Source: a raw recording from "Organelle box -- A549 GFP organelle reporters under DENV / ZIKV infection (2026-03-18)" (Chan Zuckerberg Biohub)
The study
Live A549 human lung adenocarcinoma cells, each well carrying one GFP-tagged organelle marker, are imaged in 3D every 6 h on a spinning-disk confocal in two uninfected wells, one dengue-virus well and one Zika-virus well.

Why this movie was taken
It is one of 9 fields from the Zika well (D1) with the MAP4 marker, collected to follow organelles during infection beside dengue (9 fields) and uninfected (18 fields) wells. Nobody chose it for what it shows, and it may be uneventful. Left: GFP-tagged MAP4, a marker for microtubules, as a maximum projection that may not span the whole cell depth; gamma 0.7, fixed contrast, brightest parts can saturate. Right: label-free phase of the same field, one plane, reconstructed from brightfield. 0.353 µm per pixel. Only 4 frames, at 0, 6, 12 and 18 h after the first; filming began a few hours after virus was added, exact delay and dose not given. No channel reports which cells are infected. Cells can move, divide or detach unseen between frames. Bleaching, drift and focus are uncorrected. Fields of one well may overlap and are not independent replicates.

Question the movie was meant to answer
Do the MAP4 pattern, cell shape or cell number change over 18 h in the Zika well, and if so, how?

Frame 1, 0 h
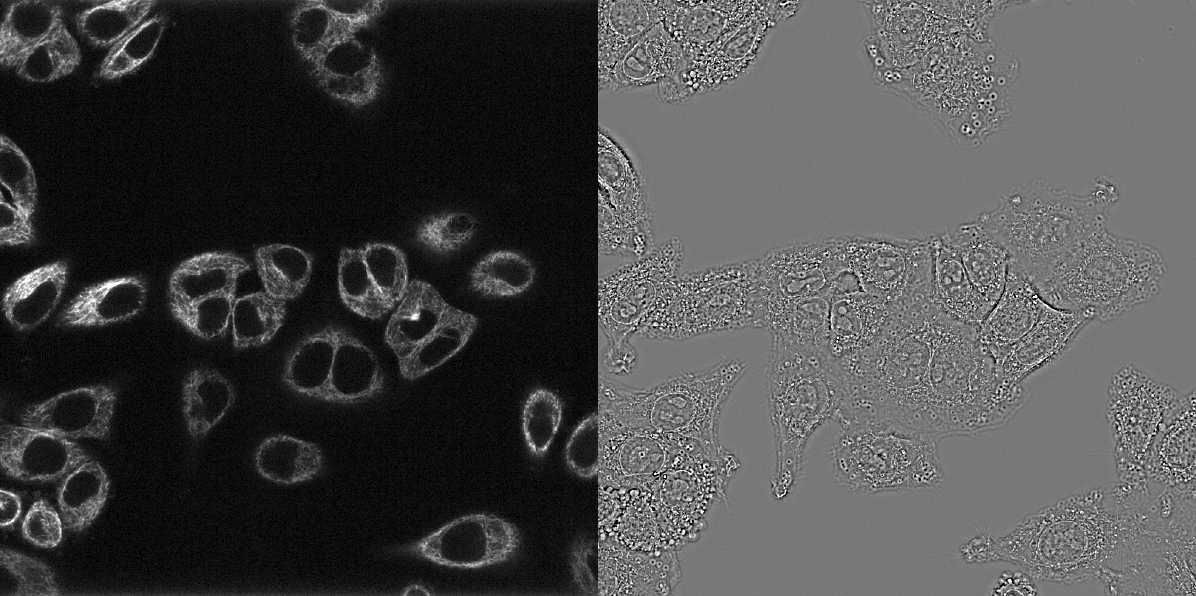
These A549 cells keep an interphase microtubule network, and nothing in it yet points clearly to infection. MAP4 binds along the microtubule lattice and stabilises it, so the GFP tag reports the tracks that position the nucleus and ER and carry motor-driven cargo. Zika replicates on ER membranes; in A549 cells themselves its replication sites cluster on one side of the nucleus in about 80% of infected cells by 24 h, with a microtubule cage around cluster and nucleus (PMC13288479), and in an astrocytoma line the nucleus bends around them (PMC8699624). The experiment asks whether anything similar, or cell rounding and loss, develops here.

MAP4 now forms fine filaments around dark nuclei, which exclude it. Many cells have a thin rim on one side of the nucleus and a denser mesh on the other, with some nuclei flattened or indented beside it. Ordinary polarity around the centrosome and Golgi could produce this, so it is a baseline to track rather than a Zika effect. Phase shows cells in flat, spread islands with open space between them, and their thin margins extend well beyond the MAP4 signal, probably because the projection misses the lowest, flattest cytoplasm. Several nuclei sit in close pairs, suggesting recent daughters or binucleate cells. I see no clear spindle. One central cell has a compact bright MAP4 focus, possibly a microtubule-organising centre, but a single frame cannot settle that.

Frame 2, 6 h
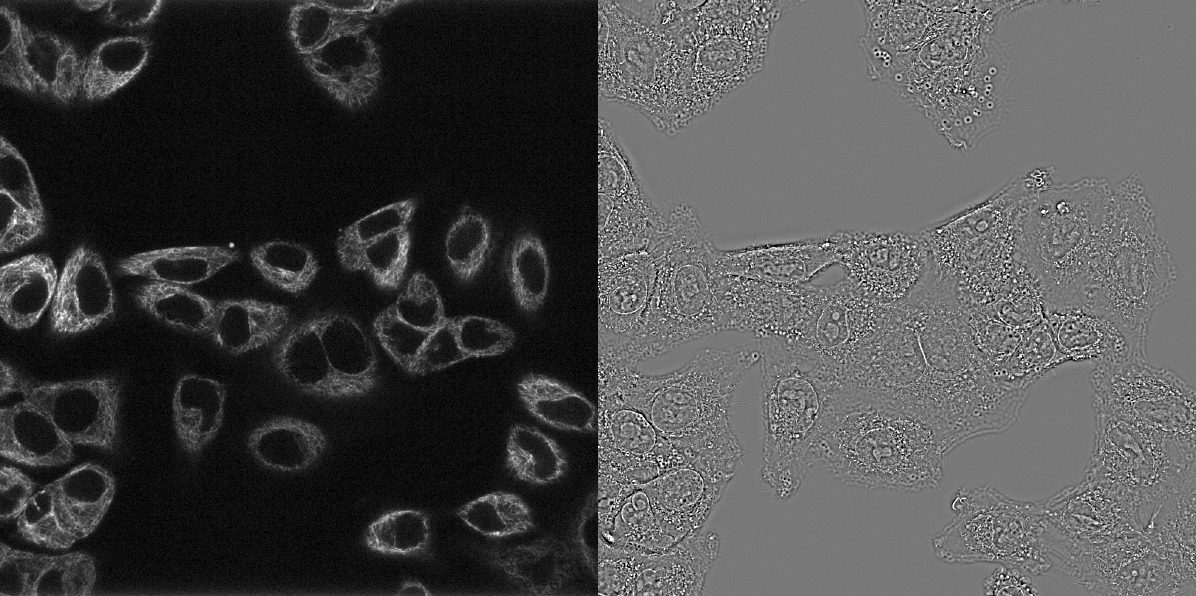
The cells keep moving and probably dividing, while their microtubules rearrange with cell shape rather than collapsing. In the tight central-left cluster, neighbours have spread apart. The cell along the free edge is now long and thin, with MAP4 filaments running along its axis, as expected when microtubules align with a stretched cell. Cell cover grows from about 52 to 61% of the field, and phase shows the formerly separate lower-right group now joined to the central island, with no obvious rounding or loss.

Where two nuclei flanked the bright MAP4 focus there now seem to be four smaller cells, and the focus is gone. Division of both is the likeliest reading, though mitosis fell between frames and neighbours could have moved in. The large central nuclear pair remains together and has begun to turn. A straight phase-bright ridge now lies between the two nuclei, which leans toward a junction between sister cells, though a binucleate cell with a membrane fold is not excluded.

One cell below the cluster, whose nucleus was already notched at 0 h, now has a larger plug of MAP4-rich cytoplasm pressing into it or lying over it. A Zika-type cage could look like this, but so could ordinary centrosome or Golgi packing, and most cells keep a similar asymmetric mesh to before. Infection remains unresolved.

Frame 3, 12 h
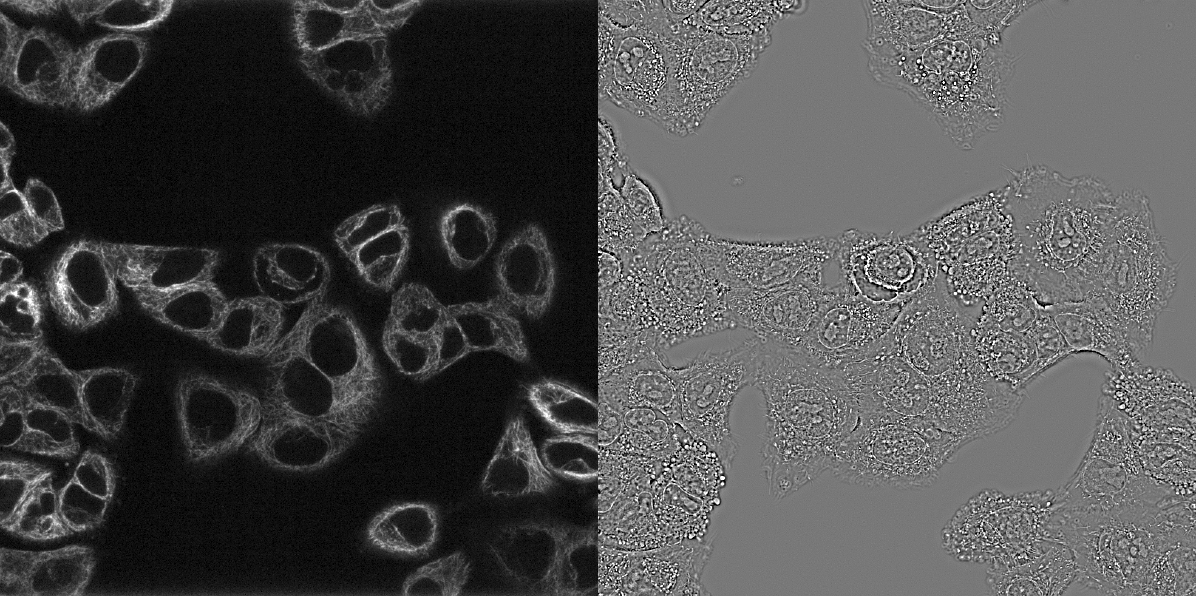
Most cells keep an intact microtubule network, but one cell on the island's upper free edge has reorganised sharply. Its MAP4 mesh is now split into an inner shell hugging the nucleus and a thin outer rim, with a MAP4-free crescent up to about 5 µm wide between them. Phase shows matching concentric boundaries, with nucleoli inside the inner body and smooth content without nucleoli in the crescent. A large vacuole pushing microtubules aside fits best, and Zika causes ER-derived vacuolation ending in paraptosis-like death in other cells (PMC6971992). In a cell engulfed by a neighbour the crescent would be the host's bent nucleus (PMC10907354), but this crescent lacks nucleoli and only one nucleus lay here at 6 h, so engulfment is less likely.

Smaller round MAP4-free holes appear in at least one cell at the left edge, and the upper cell's nuclear outline is now scalloped beside clustered phase granules. Vacuoles, lipid droplets or lobed nuclei could explain these.

The deeply indented nucleus below the cluster has become smooth and broad, which weakens the cage reading from 6 h. The central nuclear pair persists but its axis has turned by about 40° since 6 h, while its surrounding filaments fan out toward neighbours. There is still no general rounding or clear loss.

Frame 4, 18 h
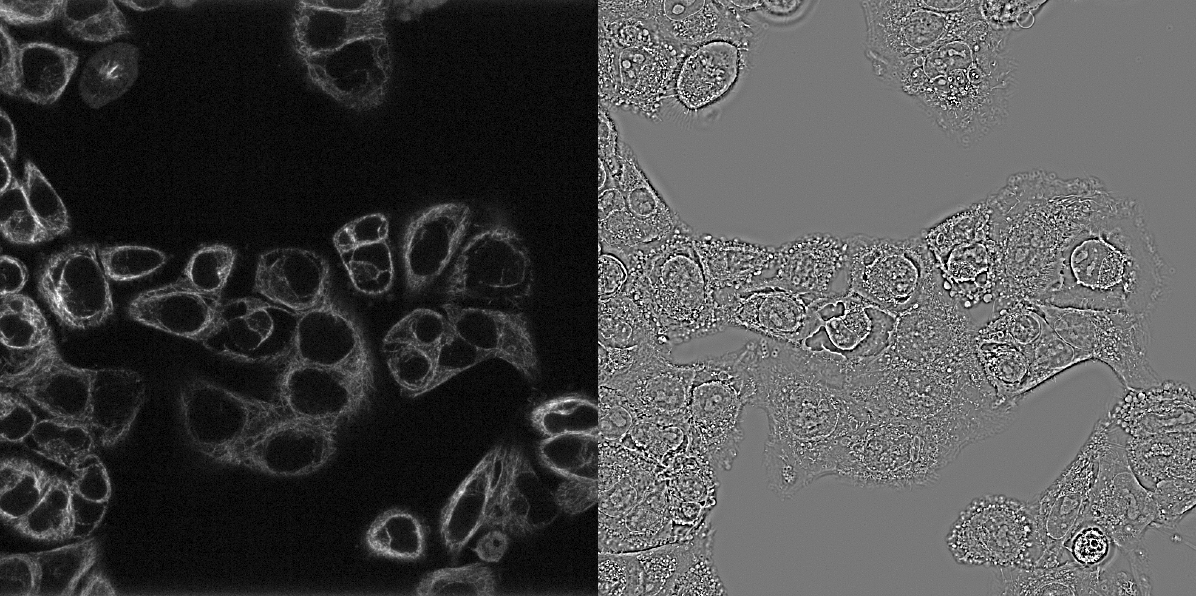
More Zika-well cells now pull their nucleus and perinuclear microtubules into a sharply bounded inner body beside smooth, MAP4-free space, while a few others still divide. The neighbour just below the 12 h crescent cell has an inner MAP4 shell beside a large smooth void. In the large cell at the island's right end, the MAP4-poor area is not itself a void: phase shows nucleus and granular cytoplasm inside a sharp circular boundary about 19 µm across, with few filaments, and a smooth zone outside it. The cell that held two stacked nuclei is split by MAP4 walls into several chambers, its margin studded with large phase-bright granules. The 12 h crescent cell has a continuous mesh again, but a bold phase boundary still rings its nucleus, so recovery may be partial. Swelling ER-derived vacuoles would fit; engulfed neighbours or fluid-filled gaps remain possible.

Two other Zika-well fields show the same shells and voids by now, whereas two uninfected fields and one dengue field show no comparable set. Steep phase boundaries fill about 15% of this field's cell area, up from 8% at 12 h, against 3 to 4% in those three. This makes an infection effect likely, though the contrast rests on a single Zika well.

In the upper left, a rounded cell has dismantled its interphase mesh into diffuse MAP4 around a bright spindle, the first clear mitosis here. The long cell on the free edge has probably divided too, since two small cells now occupy its place. A small round cell at lower right has diffuse MAP4 and dense phase contrast; it is probably dying, though mitotic rounding is possible. Most cells, including the central nuclear pair, keep networks and stay attached, so no field-wide collapse has occurred.

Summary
These A549 cells rely on microtubules to position the nucleus and ER and carry cargo, and MAP4 binds and stabilises them. Zika replicates on ER and, in A549 cells too, gathers microtubules around the nucleus and its replication sites (PMC13288479). At 0 h the networks were ordinary, with fine filaments around dark nuclei and a denser mesh on one side. By 6 h cells had moved and stretched, the lower-right group had joined the central island, and filaments followed the new shapes; a nuclear indentation in one cell, present at 0 h and deeper at 6 h, had smoothed by 12 h. At 12 h one island cell held an inner MAP4 shell separated from its rim by a MAP4-free crescent. At 18 h that cell had a continuous mesh but a bold phase ring around its nucleus, while its neighbour, the large right-hand cell and a chambered cell on the upper edge showed sharply bounded inner bodies or walls beside MAP4-poor space. One cell was in mitosis and one small round cell was probably dying. Most cells stayed spread and attached throughout.

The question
Largely answered for this well. MAP4 stays filamentous in most cells, but by 18 h several develop inner shells and MAP4-free compartments. Steep phase boundaries rise from about 4 to 15% of cell area here and to 11 to 14% in two other Zika-well fields, but stay at 3 to 4% at 18 h in two uninfected fields and one dengue field. Cell shape changes by spreading and joining, mostly from 0 to 6 h (cover about 52 to 61%, then flat), without general rounding. Cell number shows no clear loss, but growth is weak: nuclei recognisable by their dark outline go from 25 to 27 (peak 29 at 12 h), while the same rough count rises from 20 to 32 and 15 to 29 in the uninfected fields, and from 31 to 53 with dengue. Edges and voids blur these counts. Zika is therefore the likely cause of the compartments and slower growth, but no channel marks infected cells, and one Zika well cannot exclude a well effect.

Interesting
1. MAP4-free compartments with matching phase boundaries appear from 12 h and change between frames. ER-derived vacuoles fit best, because the compartments are smooth and lack nucleoli while the nucleus sits in the inner body; macropinosomes or engulfed cells remain possible. I am confident the compartments exist and that they recur across Zika-well fields, but unsure of their identity. ER and membrane markers with viral envelope or NS3 staining, filmed every few minutes in replicate wells, would separate these.

2. The central nuclear pair stays together for 18 h while its axis turns progressively by about 90°, fastest from 6 to 12 h (about 40°), and the nuclear centres move apart from about 14 to 19 µm. It could be a binucleate cell whose microtubule motors rotate the nuclei, or two sister cells rearranging; a phase-bright ridge between them at 6 h leans toward sisters. Confidence in the turn is high, and in its cause low. A membrane label and dynein inhibition would test it.

3. The cell bridging the island and the right-hand group develops a smooth, concave free edge by 12 h, retained at 18 h, with MAP4 filaments extending along it. A contractile actin cable under tension probably shapes it (moderate confidence). Actin imaging, laser cutting or myosin inhibition would test this.

